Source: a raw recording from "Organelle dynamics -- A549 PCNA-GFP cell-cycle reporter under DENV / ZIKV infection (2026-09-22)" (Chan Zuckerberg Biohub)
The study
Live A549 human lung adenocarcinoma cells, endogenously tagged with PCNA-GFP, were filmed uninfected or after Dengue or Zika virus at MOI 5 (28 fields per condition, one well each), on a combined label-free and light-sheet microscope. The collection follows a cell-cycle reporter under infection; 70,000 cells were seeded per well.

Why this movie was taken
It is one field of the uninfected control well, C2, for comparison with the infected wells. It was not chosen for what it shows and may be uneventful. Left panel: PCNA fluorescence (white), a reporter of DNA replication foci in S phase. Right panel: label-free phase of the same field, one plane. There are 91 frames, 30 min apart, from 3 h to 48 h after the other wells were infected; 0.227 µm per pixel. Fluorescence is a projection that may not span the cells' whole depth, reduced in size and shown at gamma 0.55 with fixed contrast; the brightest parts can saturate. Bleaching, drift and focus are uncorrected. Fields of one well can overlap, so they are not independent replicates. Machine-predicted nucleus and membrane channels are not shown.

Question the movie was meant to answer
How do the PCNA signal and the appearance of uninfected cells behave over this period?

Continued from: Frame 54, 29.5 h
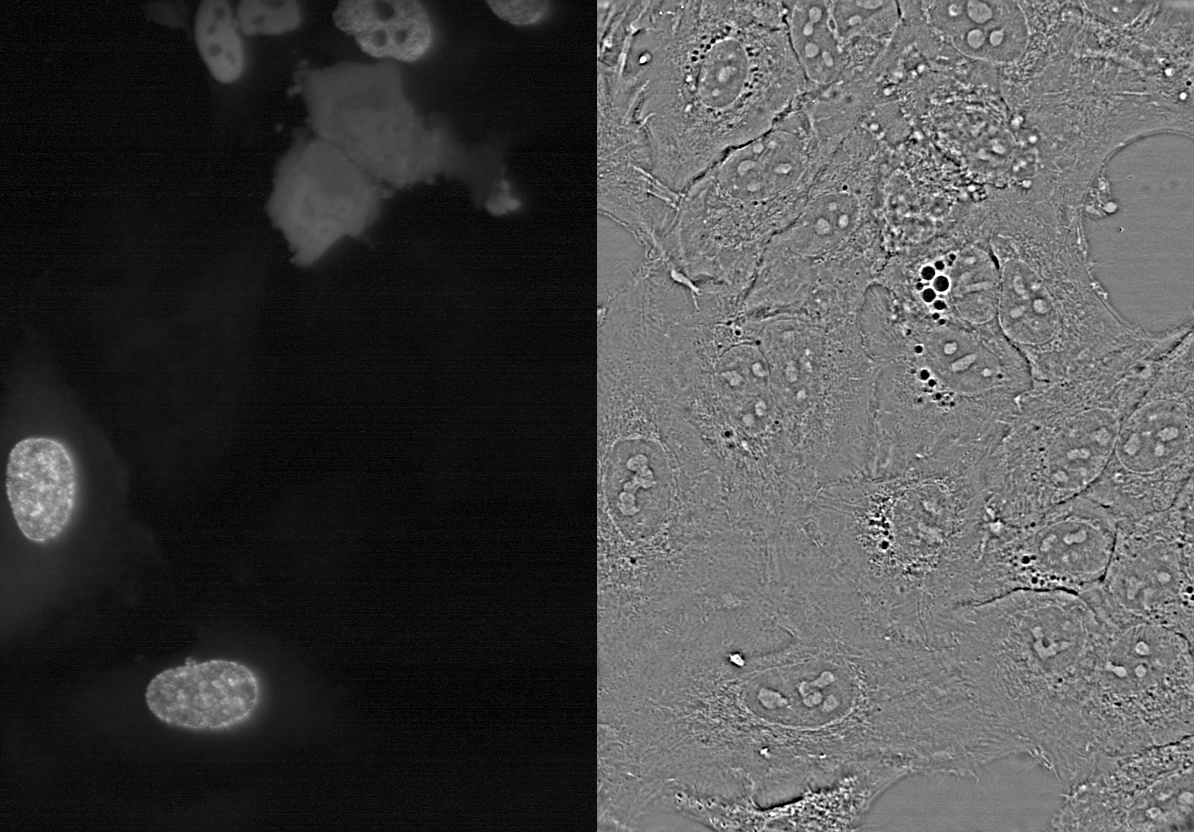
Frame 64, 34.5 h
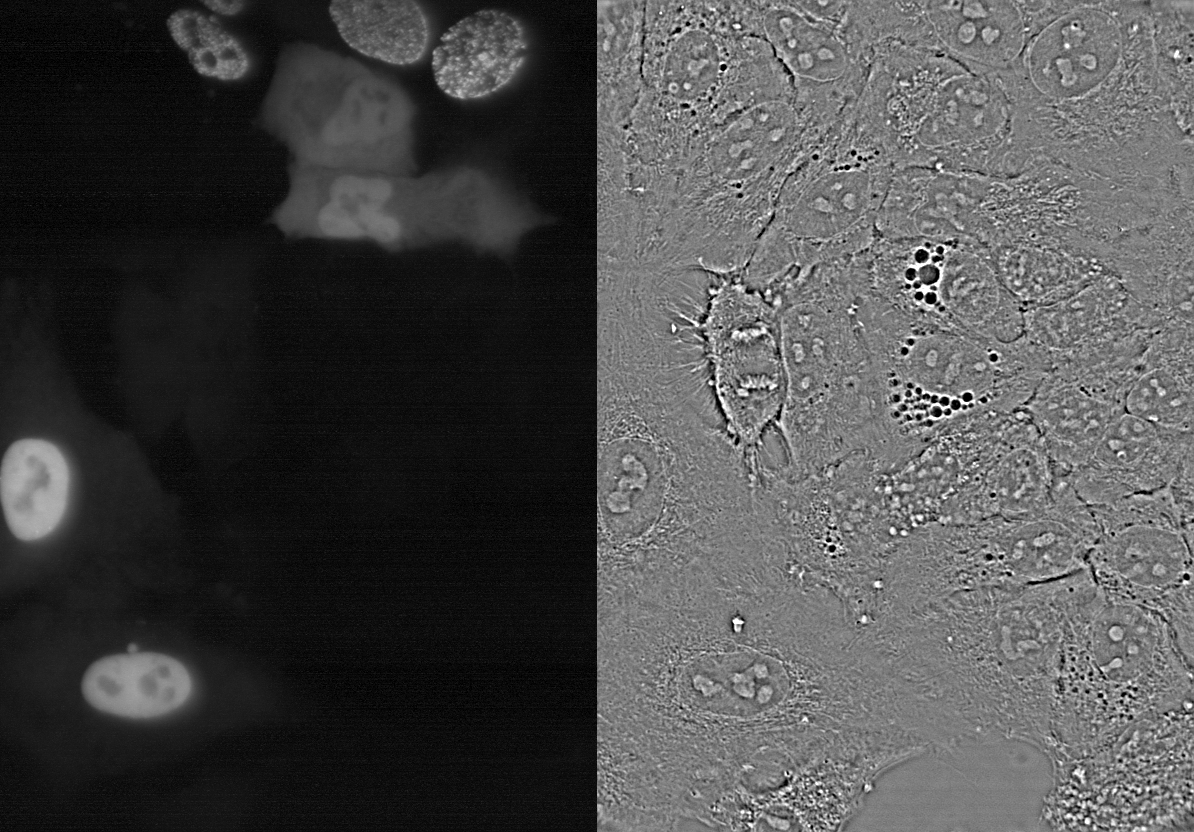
Both lower daughters finish replicating their DNA and enter G2 about half an hour apart. Their PCNA foci brighten along the nuclear border, coarsen by 32.0 h and then vanish: the lower nucleus is nearly smooth by 33.0 h, while its sister has large, bright foci at 33.0 h and only specks at 33.5 h. S phase took roughly 14–15.5 h, near the middle cell's, and ended abruptly as most remaining clamps unloaded together. The small PCNA-positive body beside the lower nucleus persists, possibly a micronucleus or nuclear bud.

The middle cell's daughters remain in G1: their nuclei, one lobed, regain PCNA, but much stays cytoplasmic six hours after cleavage. The uppermost cell reaches mid S. The once-lobed daughter beside it forms foci at 31.0 h, after a G1 of about 9–10 h, so its early misshaping did not prevent S entry.

The dim cells divide in a cluster. A vacuole-bearing one rounds at 30.5 h and forms two blebbing daughters by 31.0 h, so vacuolation did not block division. Three more round at 32.0–32.5 h, two with metaphase plates, and each becomes two bodies within half an hour. Another, flat at 33.5 h, is in anaphase by 34.5 h, with two parallel chromosome plates.

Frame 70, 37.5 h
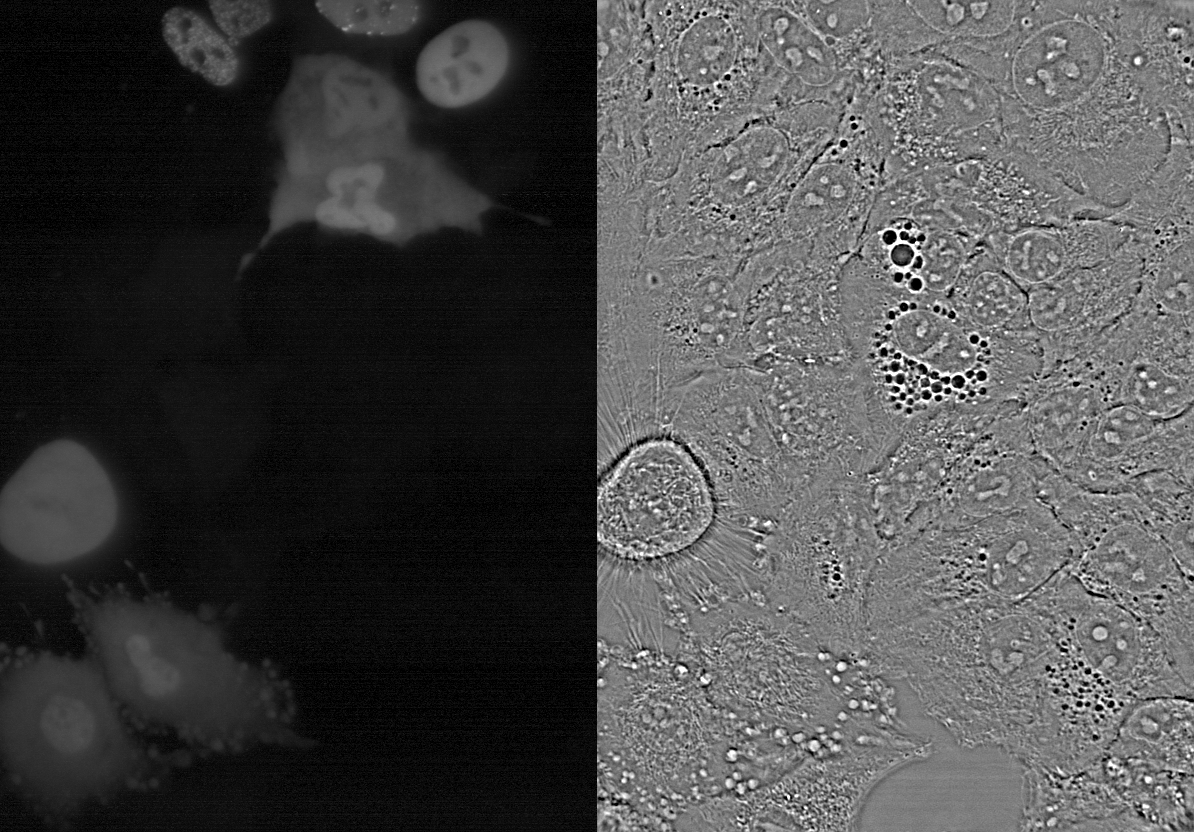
The lower daughters complete the cycle that began with their birth, giving an unperturbed cycle of about 25–26 h for the first. Its nucleus is intact at 36.0 h, PCNA fills a rounded body by 36.5 h, cleavage with blebbing is under way at 37.0 h, and two daughters are respreading at 37.5 h with small, faintly PCNA-enriched nuclei. G2 lasted roughly 3–4 h after most foci vanished. The micronucleus-like body cannot be traced through division. Its sister enters mitosis between 37.0 and 37.5 h, with a PCNA-poor central patch where chromosomes probably lie.

A tagged upper cell that entered the field already in S finishes replication: its foci become fewer and brighter, then nearly all vanish between 36.0 and 36.5 h, again indicating rapid final unloading. The uppermost cell beside it is in late S, with coarse foci at 37.0 h and only a few peripheral ones at 37.5 h.

The middle cell's daughters still lack foci nine hours after cleavage, exceeding the lower daughters' G1. The lobed nucleus persists and holds PCNA only about twice as concentrated as its cytoplasm, against 4–9 times in the lower daughters 2–5 h after birth, so reshaping or import may be impaired.

A dim cell reaches metaphase at 36.0 h and respreads by 36.5 h. A vacuolated neighbour contracts, respreads and probably divides, as one extra nucleus appears nearby.

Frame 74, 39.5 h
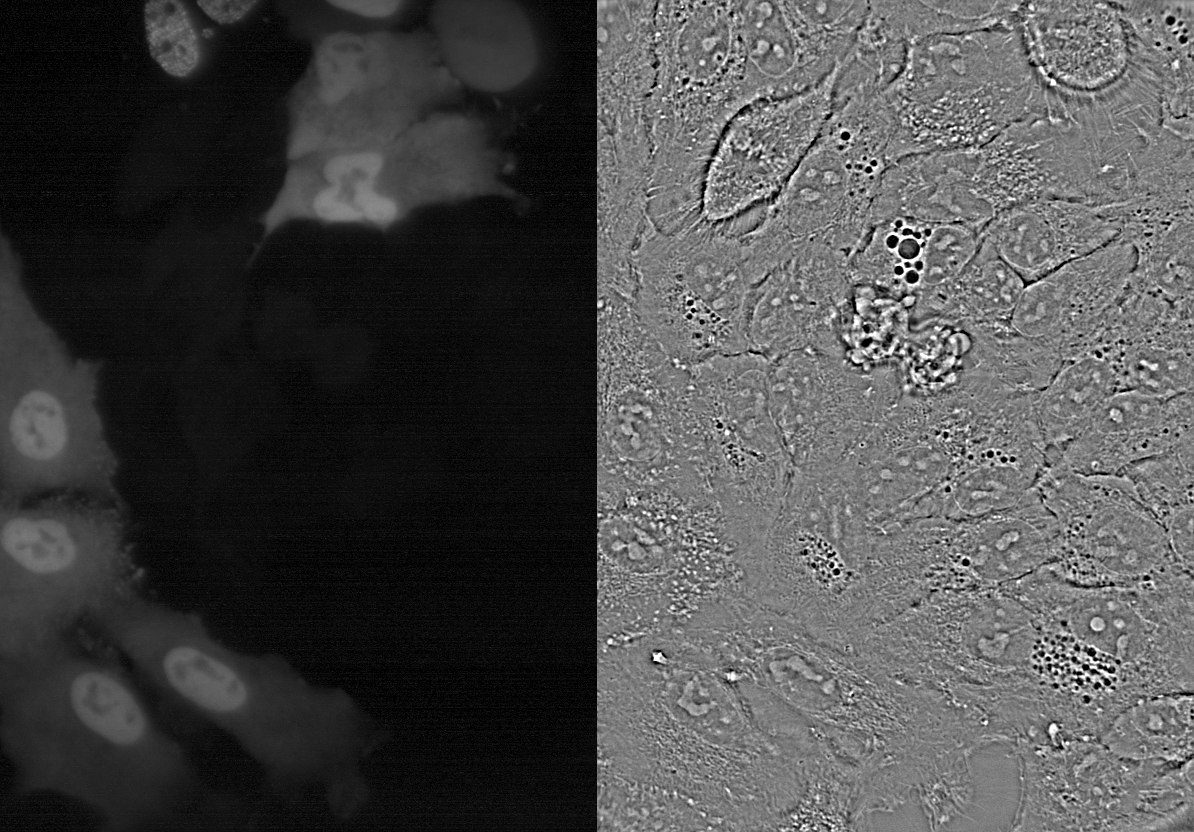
The second lower daughter completes its cycle about an hour after its sister, roughly 26.5 h after birth, so two generations have now divided without virus. By 38.0 h its rounded body has become two blebbing halves. These have flattened by 38.5 h, and PCNA contrast rises in their nuclei through 39.5 h as nucleolar gaps sharpen, probably through renewed import. The sister's pair shows how fast reshaping can be: one nucleus, dumbbell-shaped at 37.5 h, is a smooth oval by 38.0 h. The middle cell's daughters instead remain focus-free with cytoplasmic PCNA, one nucleus still lobed, 11 h after cleavage. The lobed nucleus has nonetheless brightened since 32 h, so import probably continues, and slow reshaping with delayed G1 fits better than blocked import.

The uppermost cell completes S: its last peripheral foci are gone by 38.0 h, about 12–13 h after they first formed.

The upper cell that finished S at 36.0–36.5 h enters mitosis between 39.0 and 39.5 h, when PCNA floods its rounded body; its G2 lasted about 2.5–3.5 h.

The heavily vacuolated dim cell contracts at 39.0 h and forms two blebbing bodies by 39.5 h, probably dividing; respreading would exclude death. Another dim cell has contracted, perhaps for mitosis.

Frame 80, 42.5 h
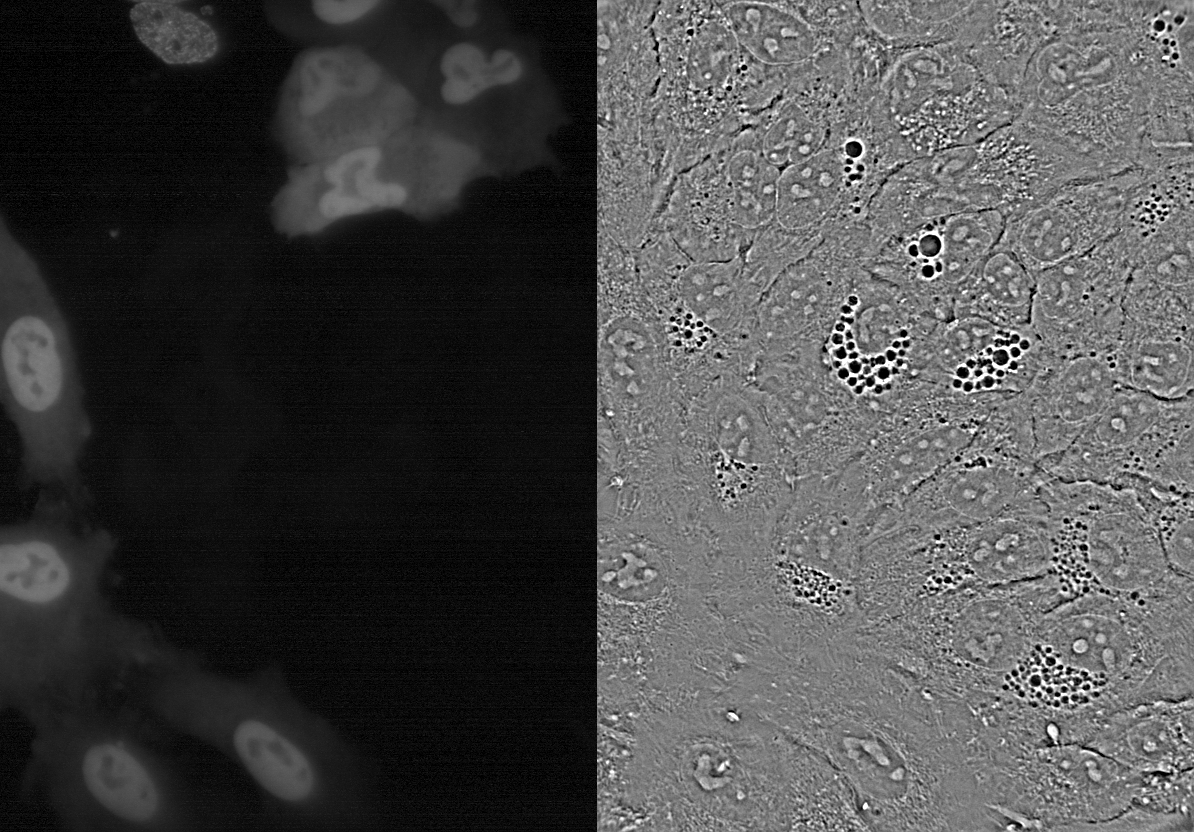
The upper tagged cell completes mitosis. Its rounded body blebs at 40.0 h, and by 41.0 h two daughters have nuclei enriched in PCNA, so import has resumed. The daughter fully in view keeps a dumbbell-shaped nucleus through 42.5 h, whereas the lower line's dumbbell resolved within 30 min. Slow reshaping is therefore not unique to the middle cell's daughters, whose nuclei remain irregular and focus-free about 14 h after cleavage, with much PCNA still cytoplasmic.

The four lower granddaughters stay in G1, 4.5–5.5 h after cleavage and still short of their parents' 6–8.5 h. Their smooth nuclei enlarge and sharpen against a dimming cytoplasm, probably through continued import and cell spreading, and the cells move apart.

The heavily vacuolated dim cell did divide: both daughters are flat by 41.0 h, which excludes the death I considered. Each inherits a large share of the vacuoles, which gather beside its nucleus. The other contracted dim cell respreads by about 41.0 h and probably divided, since an extra nucleus lies there.

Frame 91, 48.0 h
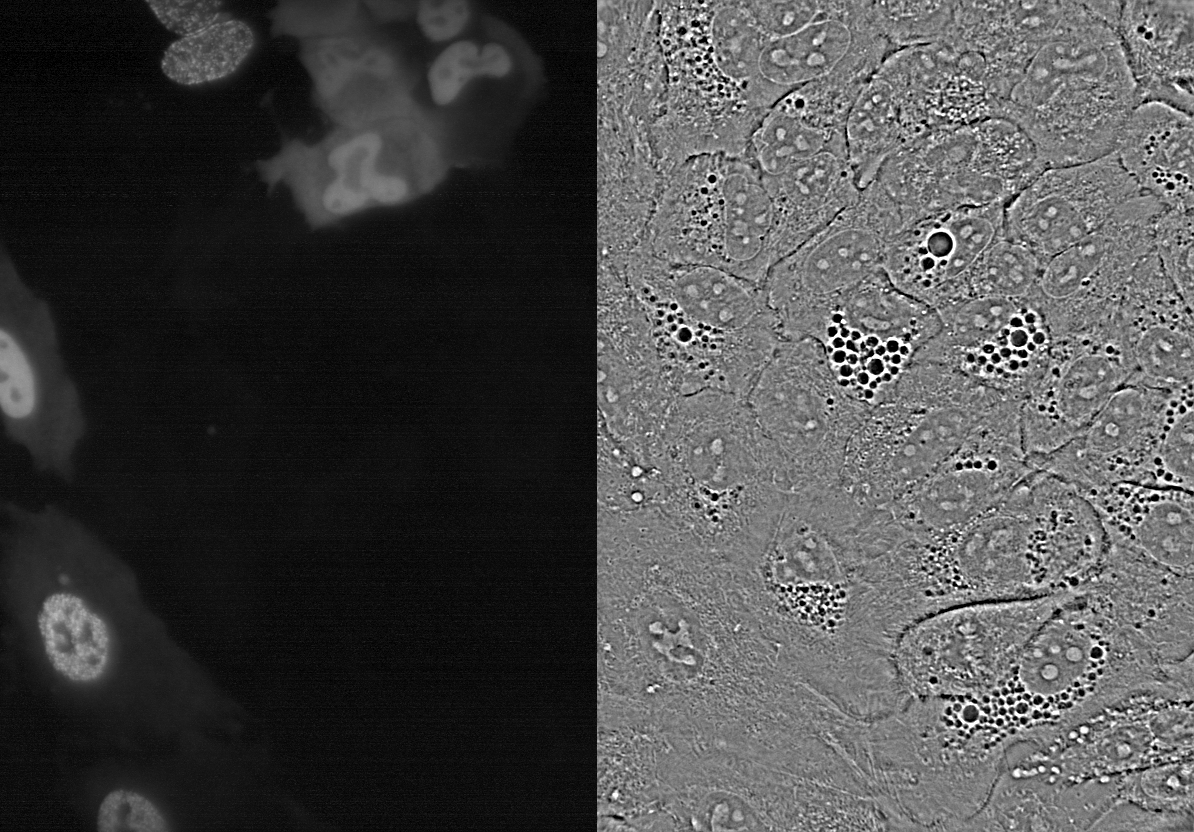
The lower granddaughters begin re-entering S phase, carrying the uninfected cycle into another round. One, near the lower edge, is smooth at 44.5 h and patchy by 45.0 h. Another is faintly grainy at most at 45.0 h but has bright foci by 45.5 h, as free clamps load at firing origins. Through 48.0 h its foci become finer and more numerous around clear nucleolar gaps, repeating the early S sequence. These G1s lasted roughly 7–8.5 h, near the parents' 6–8 h. A third granddaughter remains smooth after about 10–10.5 h, so related cells differ, and the fourth leaves view. A faint PCNA-positive body beside the second nucleus persists, possibly a micronucleus.

The once-lobed upper daughter that began S at 31.0 h still has foci and a lined border at 48.0 h, an S phase already beyond 17 h. The middle cell's daughters remain focus-free and misshapen with cytoplasmic PCNA about 19.5 h after cleavage, consistent with delayed or arrested G1. The upper daughter's bent nucleus also persists.

Dark-body clusters enlarge and appear in more dim cells, one of them growing into a single large sphere. Phase contrast alone cannot decide between fluid-filled vacuoles and lipid droplets. Both this accumulation and the variable G1 belong to the uninfected baseline.

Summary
PCNA clamps are loaded at replication forks in S phase, released into the nucleoplasm when copying ends, and dispersed through the cell when the nuclear envelope opens. The few tagged cells in this field repeated that cycle. The lower cell lost its last S-phase foci by 8.5 h, entered mitosis at 10.0–10.5 h and divided by 11.5 h. Its daughters began S at about 17.5–19.0 h, lost nearly all foci by 33–33.5 h and divided at about 37–38 h. Their cycle was therefore about 25–27 h: G1 6–8 h, S 14–15.5 h, G2 3–4 h and a brief mitosis. At least two granddaughters had re-entered S by 45.5 h. The middle cell began S at 10.0–10.5 h, lost its foci by 26.0 h and divided by 28.5 h, but its daughters remained focus-free and misshapen to the end. The uppermost cell stayed in G1 for over 22 h, then replicated from about 25.5 to 38 h. Dim neighbours divided repeatedly, making the sheet crowded, while dark cytoplasmic bodies accumulated.

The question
The movie answers this clearly for individual cells, but only partly for the uninfected population. PCNA moves through early foci (11.5 h), coarser late foci (24.0 h), smooth nuclear signal after S (8.5 and 34.5 h), and whole-cell dispersal at mitosis (10.5 and 37.5 h), before foci return in granddaughters (45.5–48.0 h). Cells flatten, round, bleb and respread, with no evident death among those followed. Dark bodies and irregular nuclei also arise without virus, here and in other fields of the same well. Few cells carry usable signal, some are related, and some leave view. One field of one well cannot give population rates or, alone, show what infection changes; uncorrected bleaching and focus also limit intensity comparisons.

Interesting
1. The middle cell's daughters keep irregular nuclei, cytoplasmic PCNA and no foci for 19.5 h after cleavage. Eleven hours after birth their nuclei hold only about 1.5–3 times the cytoplasmic concentration, against 4–9 times in the lower daughters at 2–5 h. Faulty nuclear reassembly or import could delay G1, or both could follow mitotic damage. Misshaping alone is not enough, since another lobed daughter rounded up and entered S after 9–10 h. Lamin and import reporters, with p21, p53 and 53BP1 staining, would separate these.

2. Dark perinuclear bodies appear by about 15.5 h, pass to both daughters when one cell divides, and rise from about 30 at 24 h to over 240 at 48 h. They may be lipid droplets or vacuoles, perhaps promoted by crowding or medium depletion. The accumulation is clear, but their identity is not. BODIPY and LAMP1 labelling, with varied density and medium changes, would test this, which matters because flaviviruses alter lipid metabolism.

3. G1 ranges from 6 h to over 22 h, while completed S phases last 12–16 h and one exceeds 17 h, against 7.2 h in HeLa cells (PMC3447815). The lower sisters have similar cycle lengths. Inherited CDK2 activity or p21 could set G1, and mild replication stress from the tag, the light or the cancer genome could stretch S, but this is speculative from so few lineages. A CDK2 sensor, many tracked sister pairs and EdU timing in unilluminated, untagged cells could test it.

